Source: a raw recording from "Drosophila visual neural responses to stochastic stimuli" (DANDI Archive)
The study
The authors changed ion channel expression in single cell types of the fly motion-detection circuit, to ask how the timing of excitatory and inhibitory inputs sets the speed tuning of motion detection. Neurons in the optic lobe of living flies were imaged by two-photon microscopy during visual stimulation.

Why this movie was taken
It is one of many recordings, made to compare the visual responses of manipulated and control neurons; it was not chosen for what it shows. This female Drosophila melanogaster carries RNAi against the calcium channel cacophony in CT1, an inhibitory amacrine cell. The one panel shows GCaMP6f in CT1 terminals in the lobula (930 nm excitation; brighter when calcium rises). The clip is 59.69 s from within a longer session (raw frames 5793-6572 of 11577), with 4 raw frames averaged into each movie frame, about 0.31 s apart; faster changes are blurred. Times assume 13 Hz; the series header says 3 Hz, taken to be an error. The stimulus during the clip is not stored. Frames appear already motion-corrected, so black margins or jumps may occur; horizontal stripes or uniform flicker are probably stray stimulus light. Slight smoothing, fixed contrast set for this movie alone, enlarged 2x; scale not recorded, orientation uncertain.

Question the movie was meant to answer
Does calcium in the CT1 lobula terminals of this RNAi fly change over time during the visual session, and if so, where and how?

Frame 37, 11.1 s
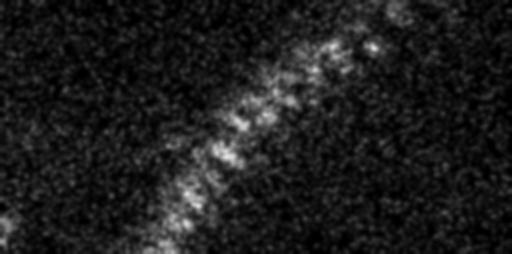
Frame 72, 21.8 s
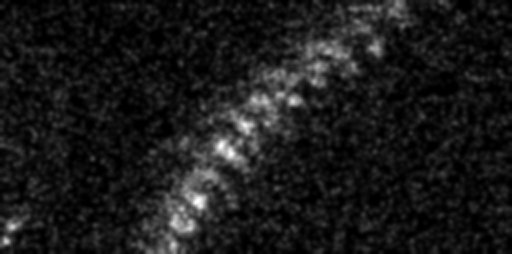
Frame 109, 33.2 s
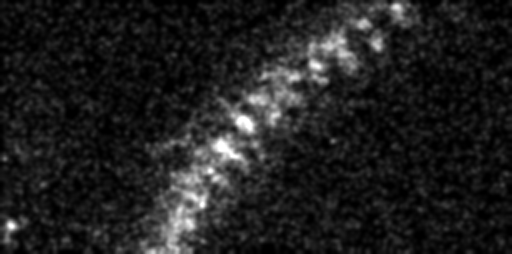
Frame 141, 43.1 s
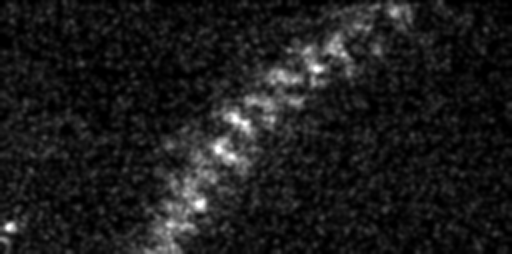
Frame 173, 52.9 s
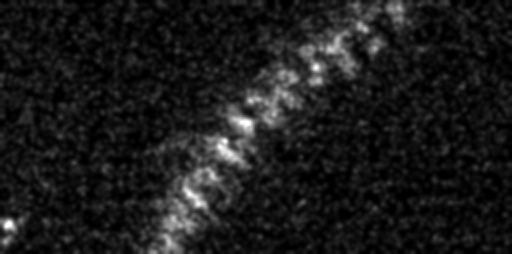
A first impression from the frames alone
Nearly synchronous brightening of all sampled CT1 terminals, starting with a brain movement. Seen: after about 30 s near rest, every stretch of the band brightens within about a second of a sideways lurch. It peaks near 40% above rest by the earlier measurements, and the same columns stay dominant. The terminals stay bright after the tissue is mostly back in place (32.3-33.8 s). Known: CT1 terminals are thought to be electrically isolated and to act locally. Inference: a whole-arbor event tied to fly movement could be a behavioural-state input, wide-field OFF drive, or depolarisation spreading through the arbor, which would be unexpected for a cell thought to work column by column. It happened once, with no stimulus record and no calcium-insensitive marker, so a contribution from depth remains possible.

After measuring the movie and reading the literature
Whole CT1 band brightens during brain lurch
In one clip of one fly, all 21 measured bright spots of the giant inhibitory visual neuron CT1 brightened together, by about 40 per cent on average, starting with the largest brain movement in the clip, and faded over several seconds; a real calcium rise is likely, but it was seen once and its cause was not recorded.

CT1 is an inhibitory amacrine cell with one terminal per column in lobula layer 1 (PMC6338461), generally regarded as working locally. Is the brightening of the whole imaged band calcium, and what does it mean?

What could not be tested comes first: no red marker or z-stack, behaviour video, stimulus record or medulla recording exists here. The event occurred once, in one of six movies.

The brightening itself is real. After 30 s with a 3.3% SD, the band climbs from frame 99 to +41% at frame 102, stays near +40% to about frame 110 and fades with a time constant near 6 s. All 12 segments rise, and all 21 beads exceed their own baseline maximum both at the peak and at +25% in frames 113-121. Segments that were nearly independent before (r 0.07) move together (r 0.70). Half-rises fall within about two frames, so no spread can be resolved.

It starts in the same frame as the clip's only large lurch, so depth is the main rival to calcium. Part of the peak probably is depth or deformation: pattern match falls to 0.933 and 0.974 where gain alone predicts 0.987, and dim beads, gaps and halo rise more in fraction than bright beads. The tail is cleaner. At +25% the match is 0.9855, exactly what a 1.25 gain predicts, and a 20% admixture of foreign pattern would have been noticed. Background and reference spot do not rise. Calcium is thus likely, about 85%, but a depth shift brightening all beads equally is not excluded. Frame averaging cannot create such a rise; single-plane imaging could contribute.

The cause is inference. Movement-related shared drive is favoured at 55%. The nearest paper opened reports broad fly-brain activity following running with a 6 s filter and accompanying flailing (PMC10495430); GABAergic neurons are recruited in walking, with optic lobe components (PMC10168698). A wide-field stimulus that startled the fly, or chance coincidence, remains possible. Spread through the arbor is not needed: separate terminals with common input would also rise together, so local processing is not contradicted.

Evidence against a rule is direct. None of five sibling movies has an equivalent event, and their lurches are followed by changes of at most about 10 points; a control jumping 97 px shows no comparable rise. Nothing can be attributed to the knockdown.

The source paper could not be opened, and its record does not mention such events. What is left as new is a single instance in identified CT1 lobula terminals.

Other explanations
1. Wide-field visual drive that also startled the fly, about 20%, untested. For: the session used visual stimuli, and CT1 gets OFF-pathway input. Against: no stray-light step at the event, though 15982963 shows such steps; weak, since this movie shows little bleed-through. Once in 60 s.
2. Depth shift or deformation as main cause, about 12%; a probable contributor in frames 97-112. For: pattern match 0.933 then 0.974 against 0.987 expected from gain; dim beads, gaps and halo rise more in fraction; peak and tail bead sizes correlate only 0.44. Against: tail match 0.9855 equals pure gain; the check detects a 20% admixture of foreign pattern (0.966), and lateral position is back. Limits: the check is blind to 1-2 px blur (0.985) and nearly so to a 10% foreign pattern (0.980), though blur lowers template slope to 0.90-0.97 rather than raising it. A shift that brightens all beads alike is not excluded; the reference spot may lie at another depth.
3. Unprompted CT1 or network event coinciding by chance with the lurch, about 10%.
4. Laser, detector gain, stray light or noise, under 3%: background and spot unchanged, over 10 baseline SDs for ten frames.
Mechanism, cutting across the above: spread of depolarisation through the CT1 arbor, about 10%. Synchrony at 0.31 s per frame cannot separate it from shared input.

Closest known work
Nearest, opened in passages: PMC10495430. Most imaged fly-brain cells follow running and flailing; their mean follows running smoothed with a 6 s filter, with a red-channel ratio against motion artefact. Same: broad, slow rise with movement. Differs: pan-neuronal cell bodies in the dorsal brain, behaviour filmed. Left as new: one instance in identified CT1 lobula terminals, with column-scale resolution, without proof of behaviour.
PMC10168698 (opened in passages): GABAergic neurons recruited in walking; optic lobe (mostly medulla and lobula) components listed for Gad. Differs: light-field regions, not CT1.
PMC6395010 (not opened, abstract): global rise with walking, not grooming.
PMC8371135 (opened in passages): CT1 carries ON and OFF information; an octopamine agonist tested on Tm9, CT1's main lobula input, sharpened its receptive field and reduced full-field OFF responses. Evoked, not spontaneous CT1 activity.
PMC6338461 (opened in passages): one CT1 terminal per column in M10 and Lo1; anatomy only.
PMC9651947 (opened in passages): walking suppresses some visual projection neurons; other cells, other sign.
PMC13211874 (opened in passages): CT1 only cited for null-direction suppression.
Meier and Borst 2019 (CT1 compartments) and Strother et al. 2018 were not retrievable; recalled leads only.

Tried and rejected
Rejected: gain or background change; saturation, 0.025% of pixels; lateral misregistration, since raw and re-registered traces coincide; depth as the sole cause of the tail.
My earlier wording 'multiplicative' is withdrawn: bead amplitude falls with brightness (r = -0.69), so an additive part or blur is present.
Could the data handling have made it? Averaging four raw frames, smoothing and fixed contrast cannot create a rise lasting over 10 s; averaging does blur the lurch frames and the onset order. Single-plane imaging can turn a depth change into brightness, the open rival. Motion correction made the black margins; the measurement region was re-registered. The 60 s excerpt limits counting of events and lurches.
Not resolvable: onset order along the band; left-edge neurite (noise SD 0.86). Lurch-triggered averages in siblings: no consistent rise. Literature searches found no paper on CT1 behaviour-linked events.

